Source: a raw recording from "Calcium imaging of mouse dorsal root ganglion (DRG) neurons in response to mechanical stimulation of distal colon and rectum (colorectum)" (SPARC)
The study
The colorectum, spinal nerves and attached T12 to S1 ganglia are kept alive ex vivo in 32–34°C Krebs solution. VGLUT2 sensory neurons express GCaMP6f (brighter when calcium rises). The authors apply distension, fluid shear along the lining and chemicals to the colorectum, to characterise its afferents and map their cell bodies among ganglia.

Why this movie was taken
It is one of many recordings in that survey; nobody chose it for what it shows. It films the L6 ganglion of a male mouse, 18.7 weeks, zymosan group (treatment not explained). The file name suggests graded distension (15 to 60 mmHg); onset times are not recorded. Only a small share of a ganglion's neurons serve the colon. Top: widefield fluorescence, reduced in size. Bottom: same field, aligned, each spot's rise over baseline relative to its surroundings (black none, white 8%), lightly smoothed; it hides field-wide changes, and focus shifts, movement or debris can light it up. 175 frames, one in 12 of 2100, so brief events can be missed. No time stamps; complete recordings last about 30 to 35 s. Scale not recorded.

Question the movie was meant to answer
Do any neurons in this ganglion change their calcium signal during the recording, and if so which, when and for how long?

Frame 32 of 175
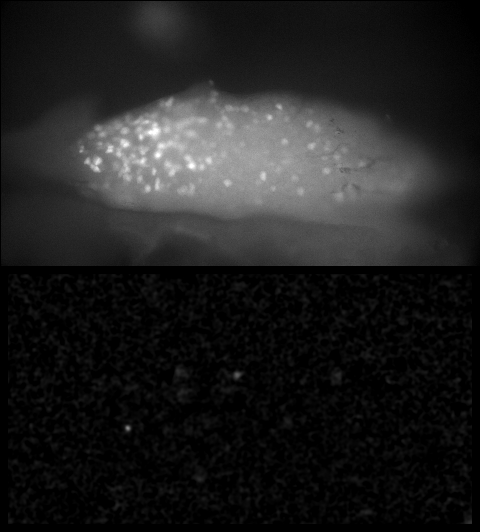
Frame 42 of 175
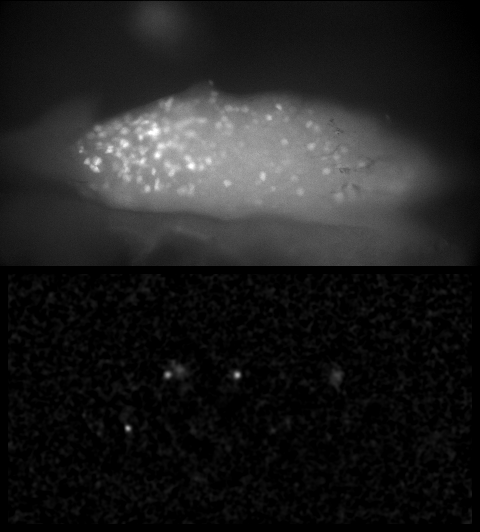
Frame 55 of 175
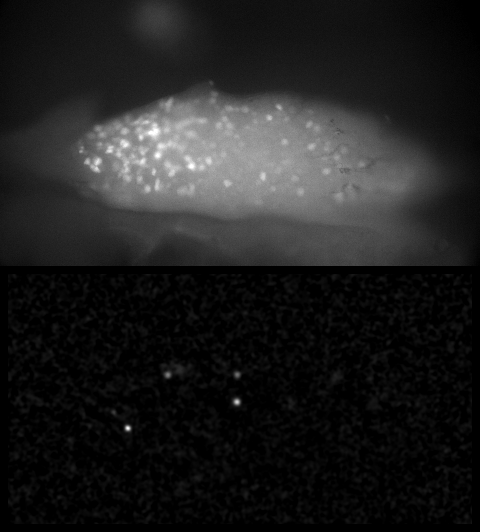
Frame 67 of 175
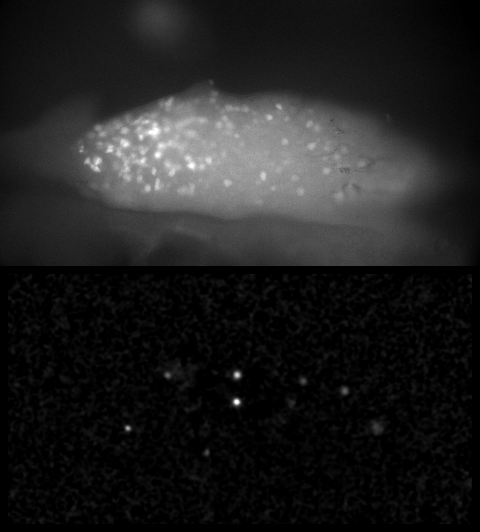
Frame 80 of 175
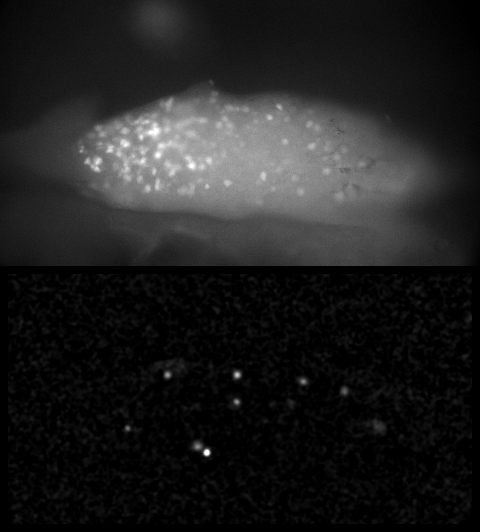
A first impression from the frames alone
One neuron fires in four regular rounds while almost all its neighbours stay silent. Frames show the same soma raised in about frames 31-58, 64-92, 96-124 and 128-156, with onsets about 32 frames apart (roughly 6 s, estimated) and no fifth round. The start of each round coincides with a small ganglion shift, so an external mechanical event, probably stepped distension, is the simplest driver. The compact shape and the silence of nearby resting somata argue for calcium over movement. This is the best colorectal afferent candidate in the recording.

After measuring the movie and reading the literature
Gut-stretch neuron: sustained then only brief responses
One sensory nerve cell lit up through four evenly spaced stimuli, very probably gut-stretching steps, and in a second recording at another focus what is probably the same cell gave only brief blips, including one at the start of each step.

A small neuron near the upper edge of this L6 ganglion fires in four of four regular rounds, and this is real. I aligned the raw fluorescence independently of the supplied panel. The soma rises to 15-17% over its lowest level, starting at frames 32, 64, 96 and 129 and ending at 57, 93, 126 and 155, with no fifth round. It appears and fades between two resting somata. The change is a compact disc, not a movement edge, and exceeds all 135 control peaks in every round and the range of 400 random sites.

The cause is inferred, because there is no pressure log or back-label. It is well supported: the ganglion shifts around the start and end of rounds, and the paper's protocol is four 5-s pressure steps. As the cell also responds strongly during shear in one movie, the paper's rules would make it muscular-mucosal.

Several measurements limit the first reading. The cell already fires irregularly before round 1. It is not alone: another soma joins in rounds 2-4, one rises weakly in all four, and a third follows faintly. Motion regressors explain 42% of the signal, as expected if movement and stimulus coincide. The flat plateau may be sensor saturation.

This is ordinary for the preparation. PMC7991386 and PMC6513768 define whole classes of such cells.

The replicate is more interesting but weaker: one cell, one pair of recordings. In the second-layer distension movie the same site gives six brief transients, four at the step onsets, lasting 4-6 frames above half peak rather than 25-30. The sustained signal is nearly gone. Even a 25%-strength copy of the first trace would have stood out (3.1% against 1.1% observed), while landmark contrast fell only 7-32%. Positions match three landmarks to about 0.3 px horizontally. So the same neuron probably changed its response, although a second neuron stacked in depth is not excluded. Under shear the same contrast appears: sustained in layer 1, sporadic in layer 2.

Why is untested. Two other step-locked cells also shortened, which points partly to the gut or stimulus, yet their first-round responses grew, so the stimulus was not simply weaker. Related changes follow inflammatory mediators in skin afferents (PMC5117853) and are inferred in cultured kidney afferents (PMC10567872); I found none for colorectal afferents. Repeated runs at one focus with a pressure trace would settle it.

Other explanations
FOR THE ROUNDS.
1. Movement or focus artefact (about 3%). For: shared timing, regressors explain 42%. Against: monopolar disc, 135 peaks and 400 random sites do not show it, sustained while displacement differs between rounds.
2. Spontaneous bursting (about 3%). For: irregular firing before round 1. Against: fixed period, ganglion shifts, other cells sharing the timing, onset-locked transients in Lyr2_2d.
3. Gut contractions rather than imposed steps (about 2%). For: would also move the ganglion. Against: exactly four rounds at a fixed period, ganglion movement at similar frames in Lyr2_2d.

FOR THE SUSTAINED-TO-BRIEF DIFFERENCE.
A. Different neuron stacked at the same x,y, with the first far out of focus (about 20%). For: the focal layer was changed, and the landmarks' depths are unknown, so this cell could lose more light than they do. Against: offsets to three landmarks agree within about 0.3 px in x, similar spot width.
B. Defocus of one unchanged response (under 5%). Blur cuts amplitude to about 6% but keeps 25-30 frames above half peak; a 25% copy would have been seen.
C. A change in the stimulus or in gut tone/filling. For: two other step-locked cells also shortened, (178,103) from 17-25 to 9-15 frames and (344,125) in rounds 2-4 from 22-26 to 14-21. Against a simply weaker stimulus: (344,125) grew in round 1 (peak 2.7 to 7.1%) and (178,103) rose in rounds 1-2.
D. Adaptation, desensitisation or sensitisation of this cell. Run order and intervals are unknown. C and D cannot be separated.

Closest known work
NEAREST, opened: PMC7991386. Same preparation, protocol and classes; four-step responders are a defined class, so the main-movie finding is known in kind. Left as new: only the possible change of one cell from sustained to brief responses between two runs, not settled here.

PMC6513768 (opened in part): 791 afferents, 90.8% in L6; 34% LT-muscular and 18.4% muscular-mucosal in L6; Fig. 3B caption: responses to four 5-s steps. No same-cell change in the passages read.

PMC5117853 (opened, passages only): GCaMP3 in skin DRG neurons; mechanical responses stable at 30-min repeats, but inflammatory soup raised 22% and lowered 27%. Same: one identified cell changes between runs. Differs: skin, soup infusion, magnitude not duration.

PMC10567872 (opened, passages only): cultured renal DRG neurons; a tonic subgroup inferred to turn phasic after CXCL1. Differs: culture, current clamp, population inference.

PMC3477568 (not opened): zymosan colorectal hypersensitivity, behavioural context.

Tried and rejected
Motion or focus as cause of the rounds: alignment, 135 control peaks, 400 random sites, difference map. Motion regression is not decisive (R2 0.42, shared timing). A residual-motion index found no frames above threshold, but was not tested on a known positive and carries no weight. Flanking somata are contaminated controls. Defocus as cause of the brief form: blur test and injected attenuated copies. A mean-per-step measure understates short transients; peak and width were used.

COULD PROCESSING HAVE MADE IT? The rounds are in the raw top panel, so the panel's smoothing and surround correction did not make them. Keeping one frame in 12 cannot create 25-frame plateaus, but hides single spikes within them and blunts transient peaks. Size reduction may mix neighbouring somata. The surround ratio can produce false negative neighbours, as seen.

The L5 plot sampled mostly edge noise and is not a quantitative negative. No saline L6 distension movie was available.

